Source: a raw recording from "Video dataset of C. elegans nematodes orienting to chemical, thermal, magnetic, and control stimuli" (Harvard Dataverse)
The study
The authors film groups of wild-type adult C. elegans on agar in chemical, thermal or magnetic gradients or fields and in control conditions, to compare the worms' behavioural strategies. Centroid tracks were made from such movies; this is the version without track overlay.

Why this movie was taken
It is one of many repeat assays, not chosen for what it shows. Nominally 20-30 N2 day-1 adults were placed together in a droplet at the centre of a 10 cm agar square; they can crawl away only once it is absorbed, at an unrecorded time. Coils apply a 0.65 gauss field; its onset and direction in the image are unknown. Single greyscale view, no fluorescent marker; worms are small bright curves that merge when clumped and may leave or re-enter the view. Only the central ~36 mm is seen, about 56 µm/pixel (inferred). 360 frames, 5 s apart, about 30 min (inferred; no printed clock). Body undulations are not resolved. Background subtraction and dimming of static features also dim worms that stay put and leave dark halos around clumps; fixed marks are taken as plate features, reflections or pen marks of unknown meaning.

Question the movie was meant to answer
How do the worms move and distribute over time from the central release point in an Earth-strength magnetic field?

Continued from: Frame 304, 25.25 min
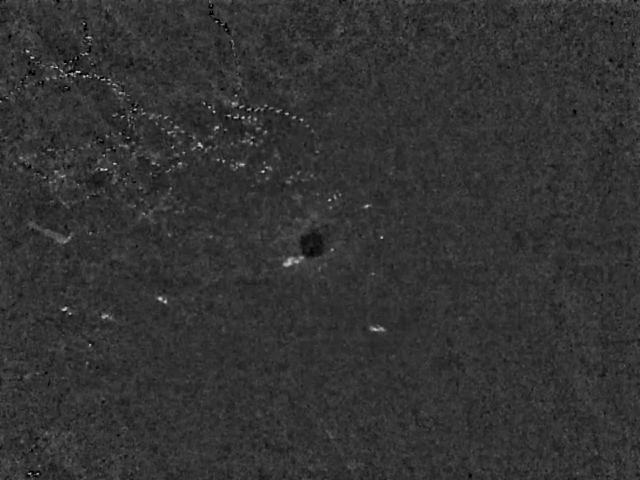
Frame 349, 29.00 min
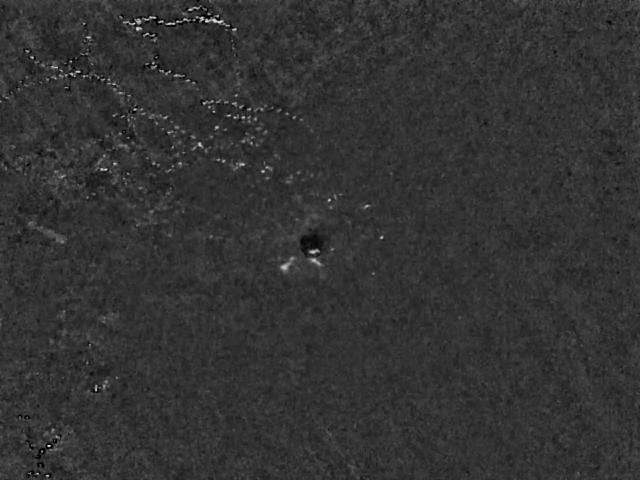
The dispersal is thinning into a few remaining worms, and the only clear traveller on the side opposite the fan has come back. It crossed below the release point at roughly 0.13 mm per second, turned in and merged with the chain there by about 26.2 min. Having reached 8 mm out, it was a complete excursion, not a departure.

The chain opened and re-formed repeatedly from about 25.75 min, and after 27 min bodies re-entered the vacated centre. One moved in and out, lying just over 2 mm away until about 28.4 min, then returning to within about 1.5 mm. Such movement makes firm trapping unlikely, though weak residual liquid or tight turning could explain the returns.

On the lower side, one adult ran about 11 mm toward the corner by about 26.7 min, at roughly 0.14 mm per second, and another crossed into that sector from the middle. Fresh grooves make bodies near the corner hard to count. One worm came into view from the edge at about 25.7 min, arced and left again a minute later, so leaving the view is not final. Far out on the upper flank, a worm ran outward, then doubled back sideways about 6 mm by about 28 min, leaving a bright beaded track.

The lean persists, but arcs and returns still fit local search as well as field guidance.

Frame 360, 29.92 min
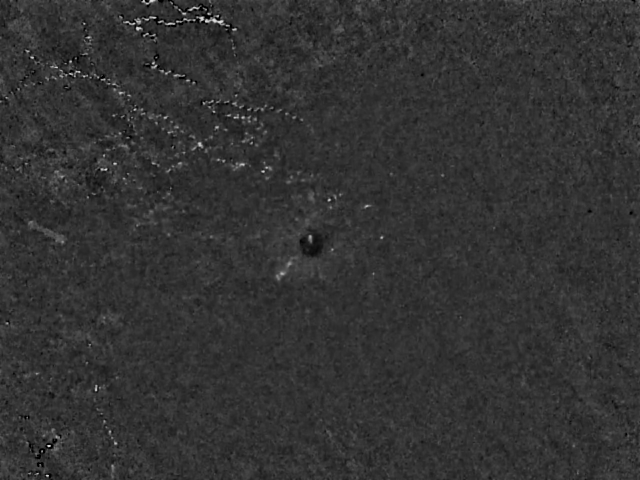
The last worms at release are still exchanging short excursions for departures, while free adults carry the dispersal out of view. At least three bodies were near the vacated centre. One reached about 2 mm toward the favoured side by 29.34 min, then turned back into the centre by 29.59 min, where it met another. From 29.67 min one of this pair crawled out toward the upper flank and is now about 2.5 mm away, moving at roughly 0.13 mm per second, while the other stays in the centre. A neighbour edged outward about half a millimetre, and its signal is now beaded and fading, so it may be resting or have left grooves.

Farther out, a lower-side adult crawled about 5 mm to the edge of view at roughly 0.09 mm per second. Its beaded track lengthened with its advance, supporting body-wave grooves. Another, which had lingered on that side, left the view at about 0.13 mm per second. On the upper flank most tracks stayed unchanged as records of past travel, but one grew by about 2 mm to the edge of view by 29.4 min, so a worm probably left there too.

The movie thus ends with exits still strongly one-sided. Without a known field direction, droplet-biased exit and local search explain this as well as magnetic guidance.

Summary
Adult C. elegans crawl by passing body waves against agar, and sensory neurons adjust how often they reverse, turn or steer. Early on, residual liquid probably denied the worms traction. At 0 min most were packed at the release point, and until about 14.5 min the clump opened and re-merged while a few worms made excursions of up to about 6 mm; one clearly crawled back before 1 min, and two more rejoined by about 11.4 min. The group then broke up: by 15.67 min strands surrounded a vacated centre, and the leader was about 10 mm out. From 16 to 25 min free adults alternated runs, typically at 0.1-0.14 mm per second, with pauses, reversals, sharp turns and loops. The release cluster re-formed repeatedly but shrank. Most leavers fanned over one side, several probably leaving the view from 19.5 min onward. One worm took the opposite side after 23.3 min, reached about 8 mm, then curved round and rejoined the release group by about 26.2 min. By 29.92 min one body lay in the centre, one had just crawled about 2.5 mm from it, another may have rested nearby, and tracks recorded earlier travel.

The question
The movie answers this partly. It shows how worms left: delayed release, then staggered, one-sided dispersal by curved runs and reorientations. The frames at 0.00 and 15.67 min show confinement and break-up; those at 18.84 and 22.42 min show the fan and looping tracks; 29.92 min shows tracks concentrated on one side and the opposite side nearly empty. It does not show whether the field caused this lean. About 90% of moving-body sightings 4-13 mm out lay on one half of the plate (directional concentration 0.69, where 1 is a single direction), but these are repeated sightings of few worms. Two sham-current recordings of the same assay were less one-sided (0.30 and 0.33), yet three other field recordings ranged from 0.20 to 0.67, with differing directions in the image. Six recordings with unknown field directions cannot separate a field effect from plate-to-plate chance. The sham clumps also stayed packed beyond 20 min, so delayed release does not need the field. Lone worms off food can hold a net course for tens of minutes without a known cue (PMC3818405), so long runs need no field either, although a lean shared by many worms does need a common cause or common start. A lopsided drop or shared exit could supply one. Looping and returns argue against a rigid common heading, but not against weak magnetic bias. Merging, exits and at least one entry from the edge prevent a reliable count.

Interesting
First, some adults left beaded tracks, the marks about 0.35-0.45 mm apart, mainly on one flank. I am fairly confident these are body-wave grooves, since they lengthened behind moving worms and then stayed; their uneven occurrence could reflect agar softness or lighting. High-resolution filming with varied agar stiffness and rotated lighting would test this, and would show whether each wave leaves one mark or two.

Second, worms repeatedly went out and came back, some from 2-3 mm even late on, others from 6-8 mm. Both worms that spent minutes on the side opposite the fan probably returned to the group. The returns are clear in several cases, but their cause is not: residual liquid could recapture bodies only near release, so tight local turning, chance or a cue left by the group must explain the longer ones. Imaging the liquid film, and releasing worms singly or onto a spot just vacated by others, would separate these.

Third, worms sometimes travelled in single file or paused together before parting. This could mean that grooves or secretions guide followers, or that touch slows them; I am unsure, because shared exits create chance meetings. Testing naive worms on fresh and used tracks, compared with randomized paths and touch-defective mutants, would help.

